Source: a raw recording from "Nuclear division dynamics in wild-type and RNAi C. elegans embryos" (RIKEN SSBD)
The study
A collection of 3D time-lapse DIC recordings of early C. elegans embryos, either wild type (N2) or with one gene silenced by RNAi, made to measure nuclear division dynamics.

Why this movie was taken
It is one recording of many, not chosen for what it shows, and may be uneventful. The embryo is recorded as RNAi of tufm-1 (Y66A7A.8); this gene and sequence name pairing is the record's and has not been checked. A second tufm-1 recording and N2 recordings are listed alongside it. Imaging is label-free DIC, so there is no fluorescent marker and grey levels reflect optical relief, not the amount of any molecule. The six panels are six focal planes of the same embryo, 3.5 µm apart, in reading order; a nucleus can pass from one panel to the next. 180 frames, 40 s apart, from 0 to 119.3 min; time since fertilisation is not recorded and anterior is not marked. Stated scale 0.158 µm per pixel, but frames were shrunk, so it may not apply to the displayed pixels. Each frame was divided by its median brightness, so overall brightness changes are not meaningful. 21 frames are missing and black.

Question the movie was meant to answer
When and where do nuclei divide in this RNAi-treated early embryo, and does this differ from wild type?

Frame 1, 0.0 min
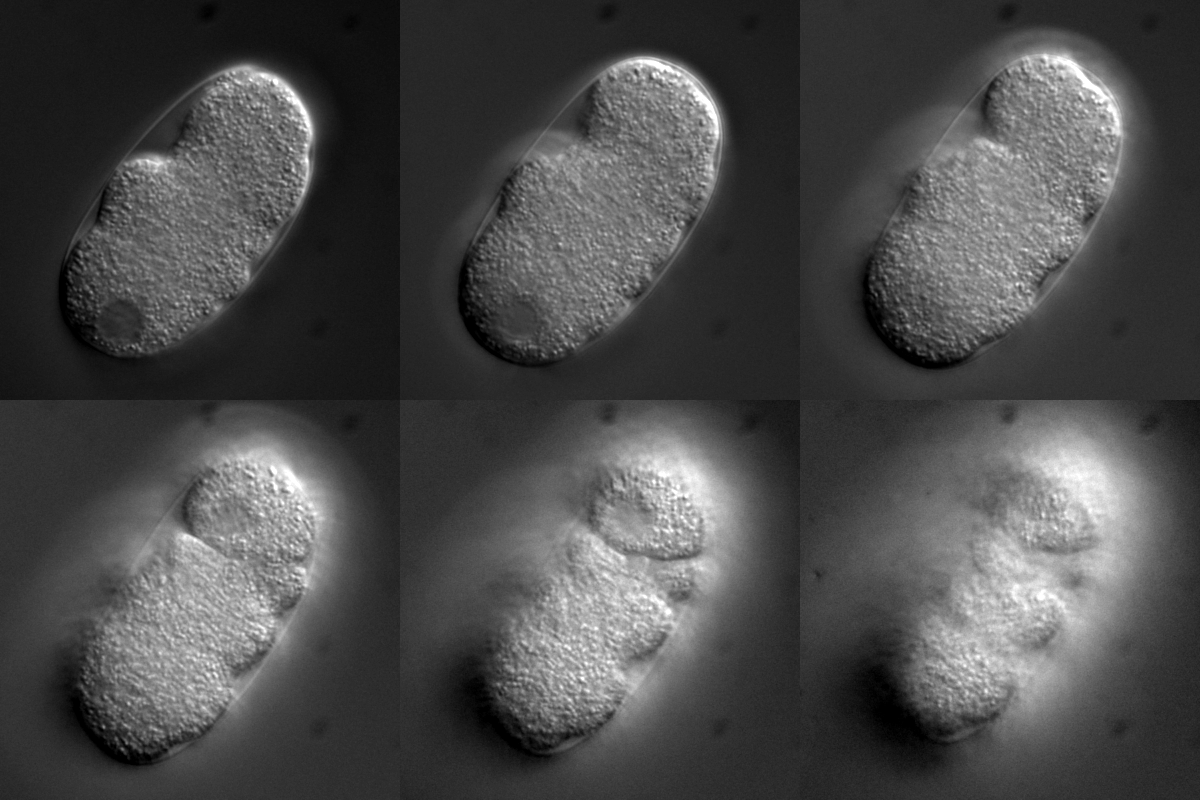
This is a C. elegans embryo, probably a single fertilised cell, enclosed in its eggshell and packed with yolk granules. Normally the sperm centrosomes break the symmetry of the actomyosin cortex, which flows anteriorly, ruffles and draws in a transient pseudocleavage furrow. The maternal pronucleus then travels along microtubules to the paternal one, and the first spindle divides the cell unequally into AB and P1, which divide asynchronously. If the record's gene name is right for the silenced sequence, tufm-1 should by homology encode the mitochondrial elongation factor Tu, so its loss could limit mitochondrial translation and ATP supply. The recording asks whether nuclear division timing or position changes; one embryo cannot settle that.

The cell now appears to be at the pronuclear stage, with its cortex strongly contracting. Two granule-free discs, most likely the pronuclei, lie near opposite ends and in different focal planes, one shallow and one deep. A deep furrow on one side and several indentations on the other fold the surface, yet granular cytoplasm runs unbroken past the furrow in the upper planes, which favours pseudocleavage. In deeper planes the furrow nearly isolates one lobe, so an unfinished or abnormal cleavage remains possible. Pronuclei moving together and the furrow relaxing would settle this. I cannot yet assign anterior.

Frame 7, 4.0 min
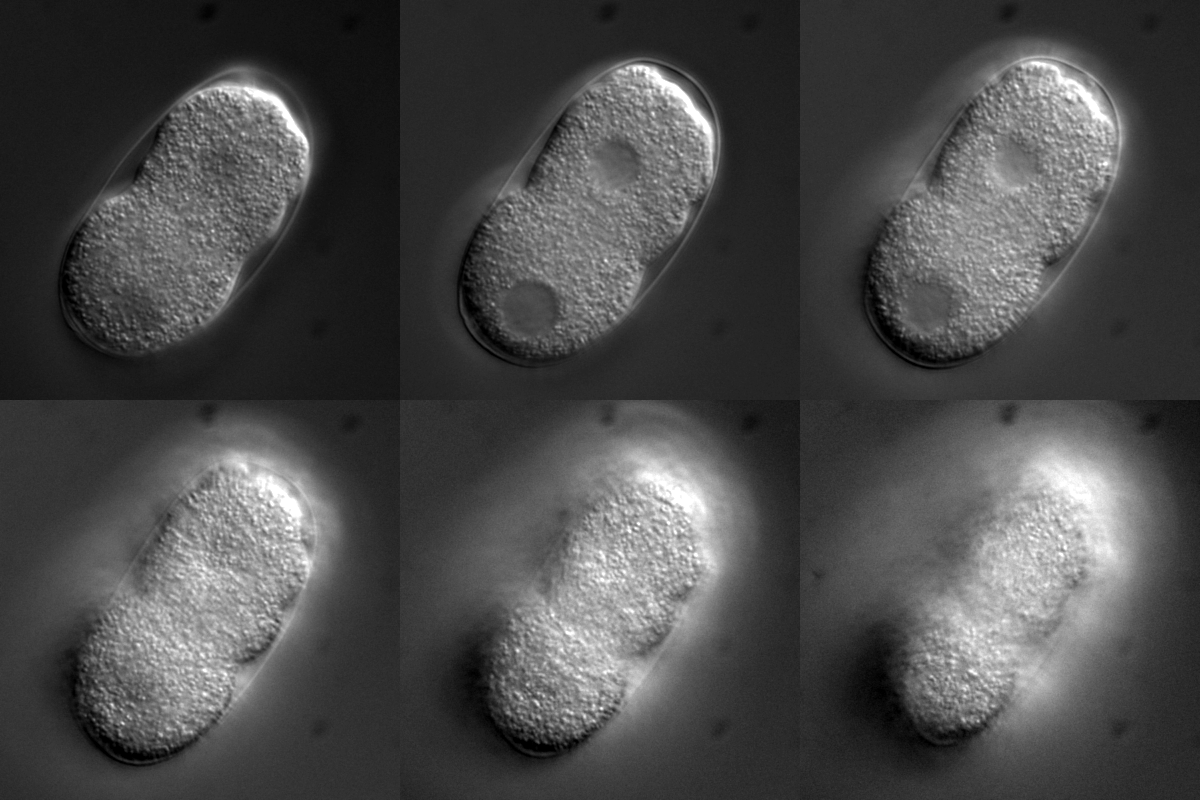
The embryo is resolving its scattered cortical contractions into one pseudocleavage furrow while the pronuclei begin to approach. The deep side furrow and the multiple folds smooth out over the first two minutes, and a shallower constriction then remains on both sides near mid-cell. The lobe that looked nearly isolated in deep planes has rejoined the cytoplasm, so an unfinished cleavage is now unlikely. This fits actomyosin contractility becoming confined to one cortical domain, although DIC cannot show myosin.

The initially deep nucleus moves inward from its pole and up through the planes, while the other shifts only slightly from its end. Both look larger and more sharply bounded, probably because they are swelling by nuclear import, although focus contributes. The travelling nucleus is probably maternal, pulled by dynein along sperm-aster microtubules; its end would then be anterior. The smoother cortex around the other pole supports that tentatively. The pronuclei remain well apart, and no spindle is visible.

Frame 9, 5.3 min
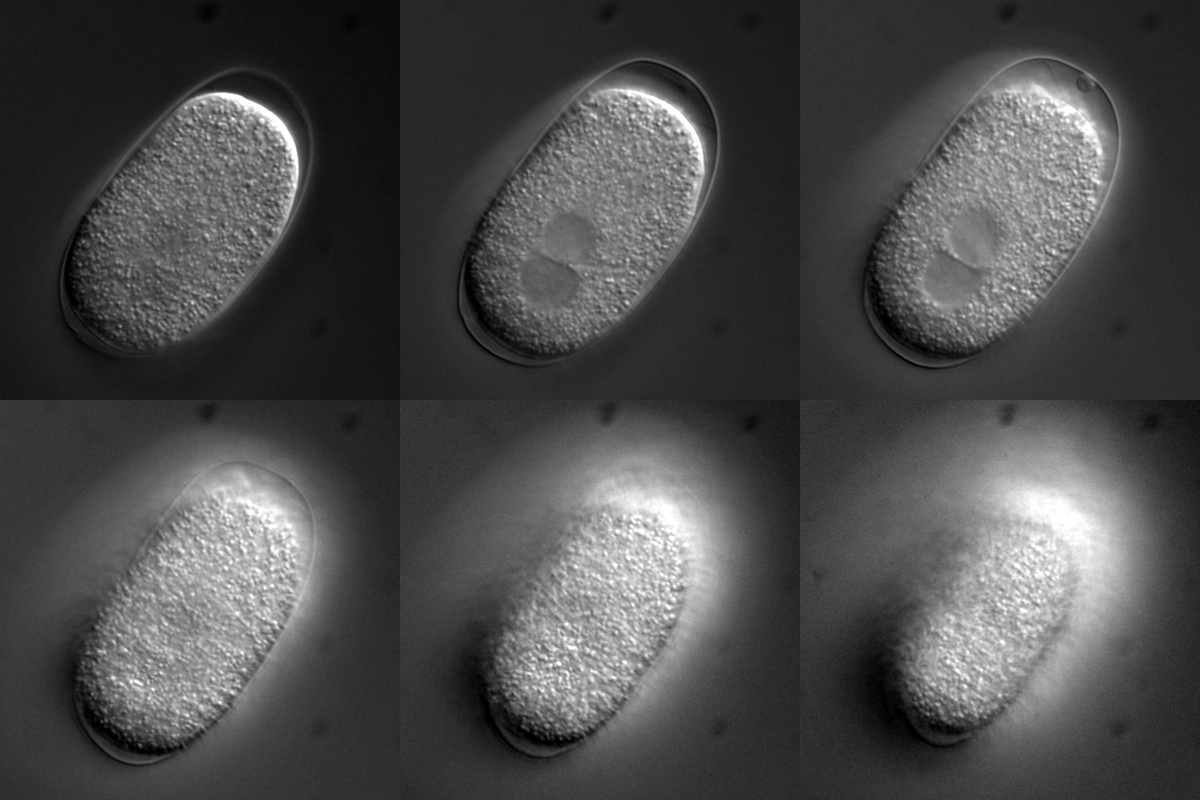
The pronuclei have met, and the pseudocleavage furrow has relaxed at the same time, which settles the earlier question in favour of pseudocleavage in a one-cell embryo. The far pronucleus does most of the travelling, moving past mid-cell and covering more ground in the second 40 s than the first, while its partner shifts only a little inward. This quickening fits dynein hauling the maternal pronucleus along sperm-aster microtubules as it nears the centrosomes, though neither is resolved here. They abut well off-centre, so the end nearer the meeting point is very probably posterior. A small round body, probably a polar body, in the widened gap at the opposite end supports that as anterior.

The cortex is now smooth, and the cell has rounded away from the anterior eggshell, probably as cortical contractility falls. Both nuclei remain distinct across a sharp boundary, so mitosis has not visibly begun. Nothing here clearly departs from wild type.

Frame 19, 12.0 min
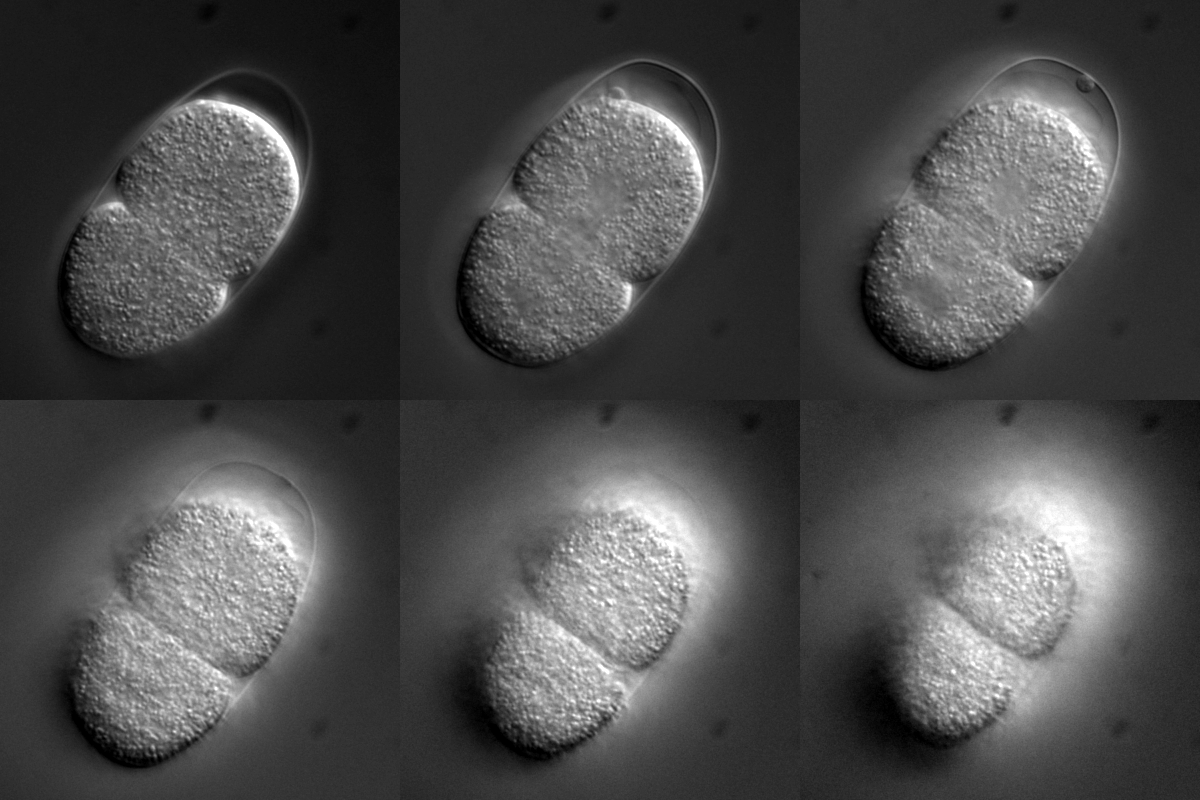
The embryo has centred and turned its joined pronuclei, entered mitosis and is now dividing unequally into a larger AB and a smaller P1. The pair travels from posterior to near mid-cell by 7.3 min, and the pronuclei, side by side along the long axis at 6.7 min, lie one over the other by 8.0 min. That fits the wild-type rotation that brings the two centrosomes onto the long axis, probably by dynein pulling on astral microtubules; the centrosomes themselves are not resolved. The nuclear outlines fade to a remnant by 8.7 min, so envelope breakdown probably falls around 8–9 min.

Cytoplasm remains unfurrowed at 10.7 min, yet at 11.3 min a boundary already crosses the deep planes while the shallow planes are only notched; by 12.0 min deep furrows cut the shallow planes too. This is contractile-ring constriction after anaphase, and its lopsided closure is as known in wild-type zygotes. Yolk-poor areas in both halves probably mark separating spindle poles; chromosomes are not resolved. The posteriorly placed furrow fits PAR-dependent cortical pulling displacing the spindle. The RNAi treatment has not blocked this first division, and no gross delay is evident.

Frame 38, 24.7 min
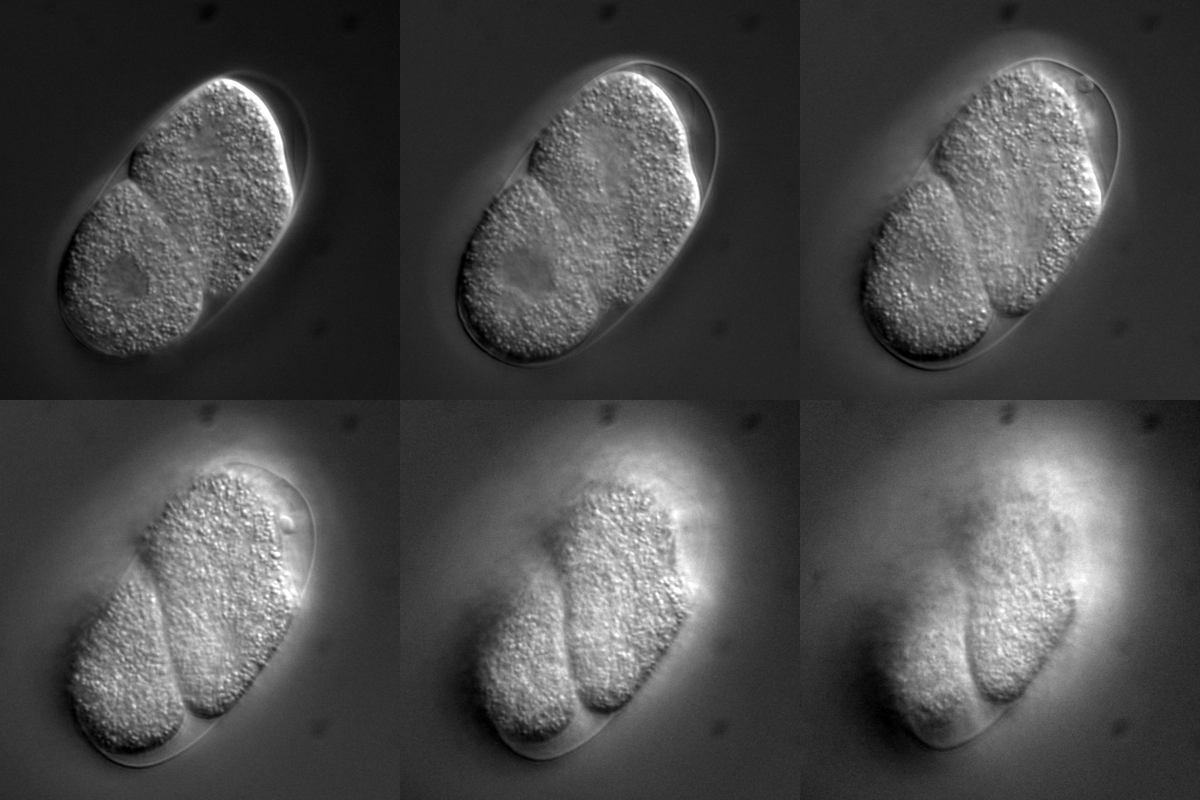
The embryo has completed its first division, and AB now divides ahead of P1, the asynchrony expected at the two-cell stage. Both daughters have interphase nuclei by 16.0 min, swollen into clear discs by 18.7 min, probably through nuclear import. By 22.7 min AB's nucleus has lost its crisp edge, suggesting envelope breakdown is near or under way, while P1's nucleus stays distinct and has moved from near the posterior end toward its cell's centre.

Between 22.7 and 24.7 min AB elongates and slides one end back alongside P1. A long yolk-poor zone and an indentation on its outer side point to anaphase and early furrowing. Confinement by the eggshell probably skews the spindle; the posteriorly displaced end should become ABp, marking the future dorsal side. P1 keeps a smaller, angular nuclear area, perhaps late prophase. In wild type, PAR-dependent cell-cycle regulators and checkpoint activity delay P1; this order looks preserved here, with AB's timing broadly normal.

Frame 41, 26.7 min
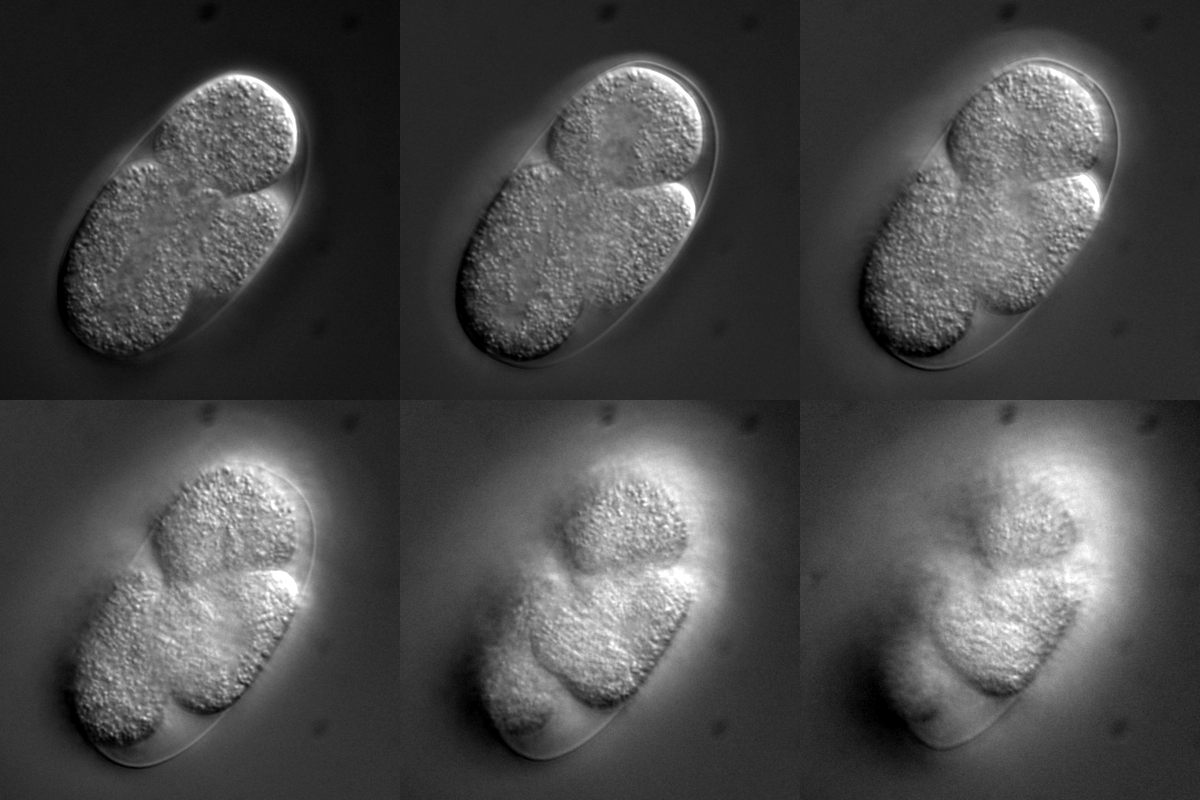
AB is completing cytokinesis into ABa and ABp while P1 enters mitosis, so the embryo is moving from two cells toward four. AB's outer indentation deepens by 25.3 min and becomes a sharp cleft by 26.0 min, entering mainly from the outer, dorsal side, with the deep planes separated first. By 26.7 min a boundary separates the two cells in most planes, though a remaining bridge cannot be excluded. A yolk-poor patch in ABa probably marks its spindle pole and reforming nucleus.

P1's nucleus shrinks and blurs by 25.3 min, then gives way by 26.0 min to a yolk-poor zone stretched along the long axis, placing envelope breakdown probably about here. P1 itself elongates to press against ABa. This fits a spindle turned onto the anterior–posterior axis by cortical dynein, probably in anaphase by 26.7 min as the yolk-poor zone lengthens, but no furrow crosses P1 yet.

P1 therefore trails AB by roughly two minutes, as in wild type. ABp's shift alongside P1 supports the earlier dorsal assignment.

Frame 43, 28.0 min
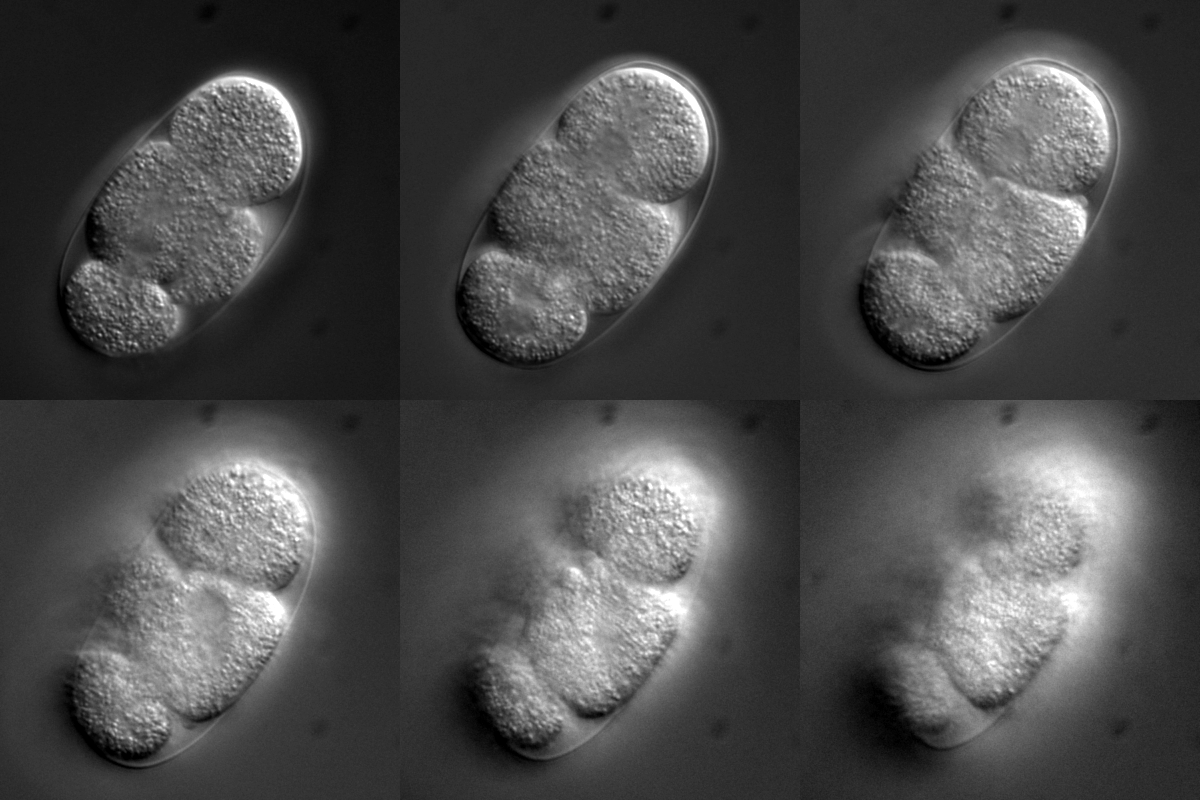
P1 is cleaving unequally into EMS and a smaller posterior P2, bringing the embryo to four cells. By 27.3 min the furrow separates P2 in the deeper planes while shallow cytoplasm is still joined along P1's outer side; by 28.0 min a cleft crosses all the planes where both cells are visible. Such lopsided closure again fits an eccentrically constricting actomyosin ring, and the smaller P2 fits a spindle pulled posteriorly under PAR control. A residual midbody bridge would not be resolved.

AB's daughters are ahead: ABa and ABp round up against a sharp boundary, and ABp holds an oval yolk-poor area, probably a reforming nucleus. Patches in EMS and P2 are probably spindle-pole regions or early nuclei.

P1's furrow trails AB's by about two minutes, supporting preserved asynchrony. EMS lies between ABa and P2 beside ABp, the usual diamond. In wild type, P2's contacts signal to ABp through Notch and to EMS through Wnt, though signalling is invisible here.

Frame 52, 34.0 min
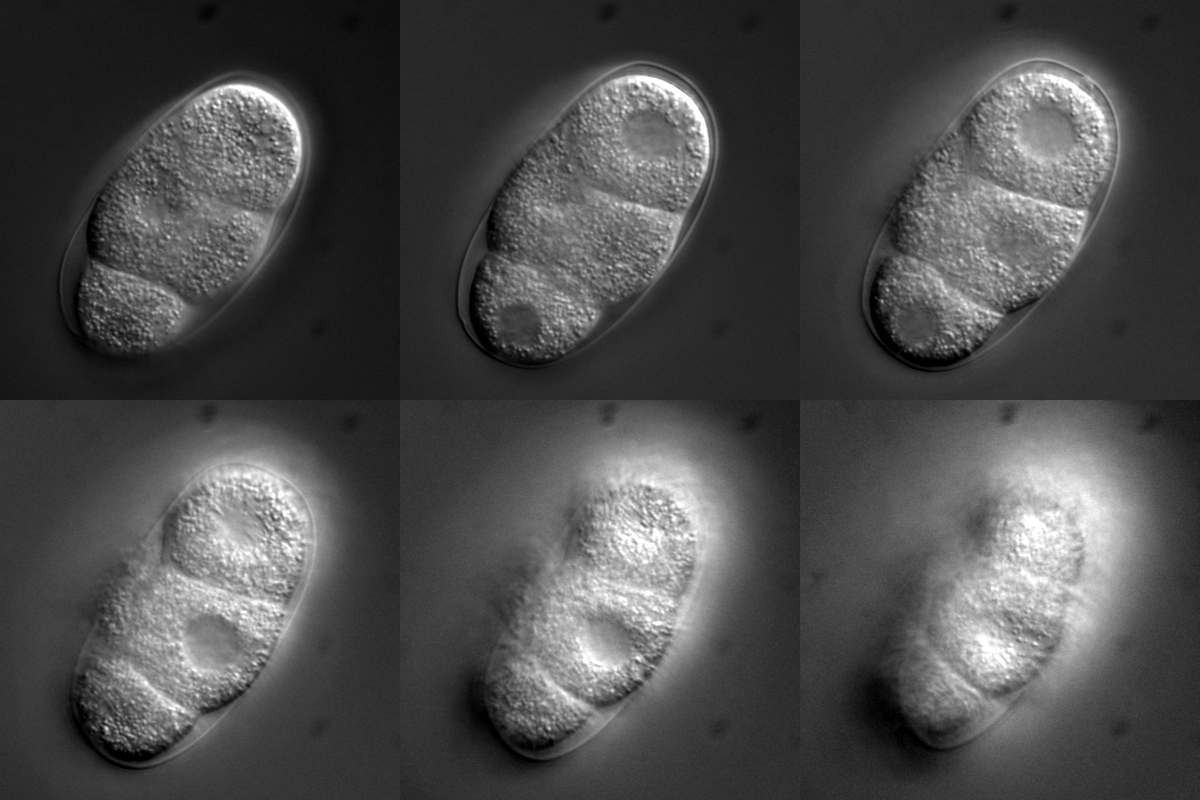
All four cells have left mitosis and rebuilt interphase nuclei. Small discs in ABa and both middle cells sharpen from about 29.3 min, while P2's yolk-poor area becomes a clear disc around 30.7–32.0 min. The nuclei in ABa and ABp then enlarge markedly by 34.0 min, probably through nuclear import and S phase, although DNA replication is invisible here. EMS's shallow nucleus is clear at 32.0 min but not at 34.0 min. Since the nuclei in ABa and P2 also shift between planes, it has probably moved out of focus, though early envelope breakdown cannot be excluded.

The cells also relax after cytokinesis: round lobes and open clefts give way to broad, flattened contacts, and P2 becomes wedge-shaped against its neighbours. Reduced mitotic cortical tension and cadherin adhesion probably drive this.

No cell has a new furrow. Naming the deeper middle cell ABp and the shallower EMS remains provisional; ABp should next divide with ABa, before EMS.

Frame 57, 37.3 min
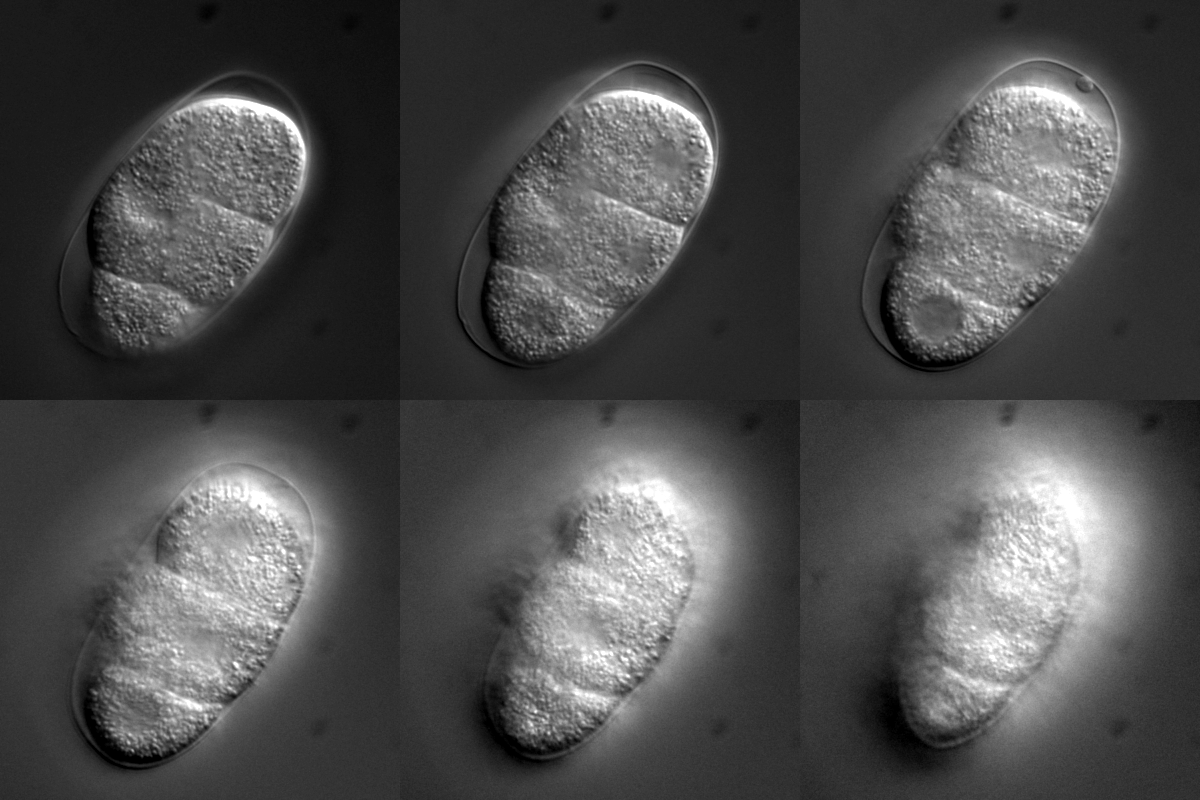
ABa and the deeper middle cell enter mitosis almost together, while P2 stays in interphase or early prophase. Both nuclei are still large, clear discs at 34.7 min; their outlines soften by 36.0 min and have largely dissolved into granular cytoplasm by 37.3 min, so nuclear envelope breakdown probably falls around 36–37 min. CDK1–cyclin B normally drives this step. Small yolk-poor patches left in both cells may be spindle regions, but neither chromosomes nor spindle axes are resolved, and no furrow has appeared.

This near-synchrony supports naming the deeper cell ABp, since sister AB cells normally divide together. P2's nucleus remains sharply bounded, fitting the slower germline-lineage cycle, whereas EMS's nucleus cannot be followed well enough to stage.

The anterior surface also rounds away from the eggshell, exposing the probable polar body again. ABa's mitotic cortical tension probably contributes. The order of divisions still looks wild-type.

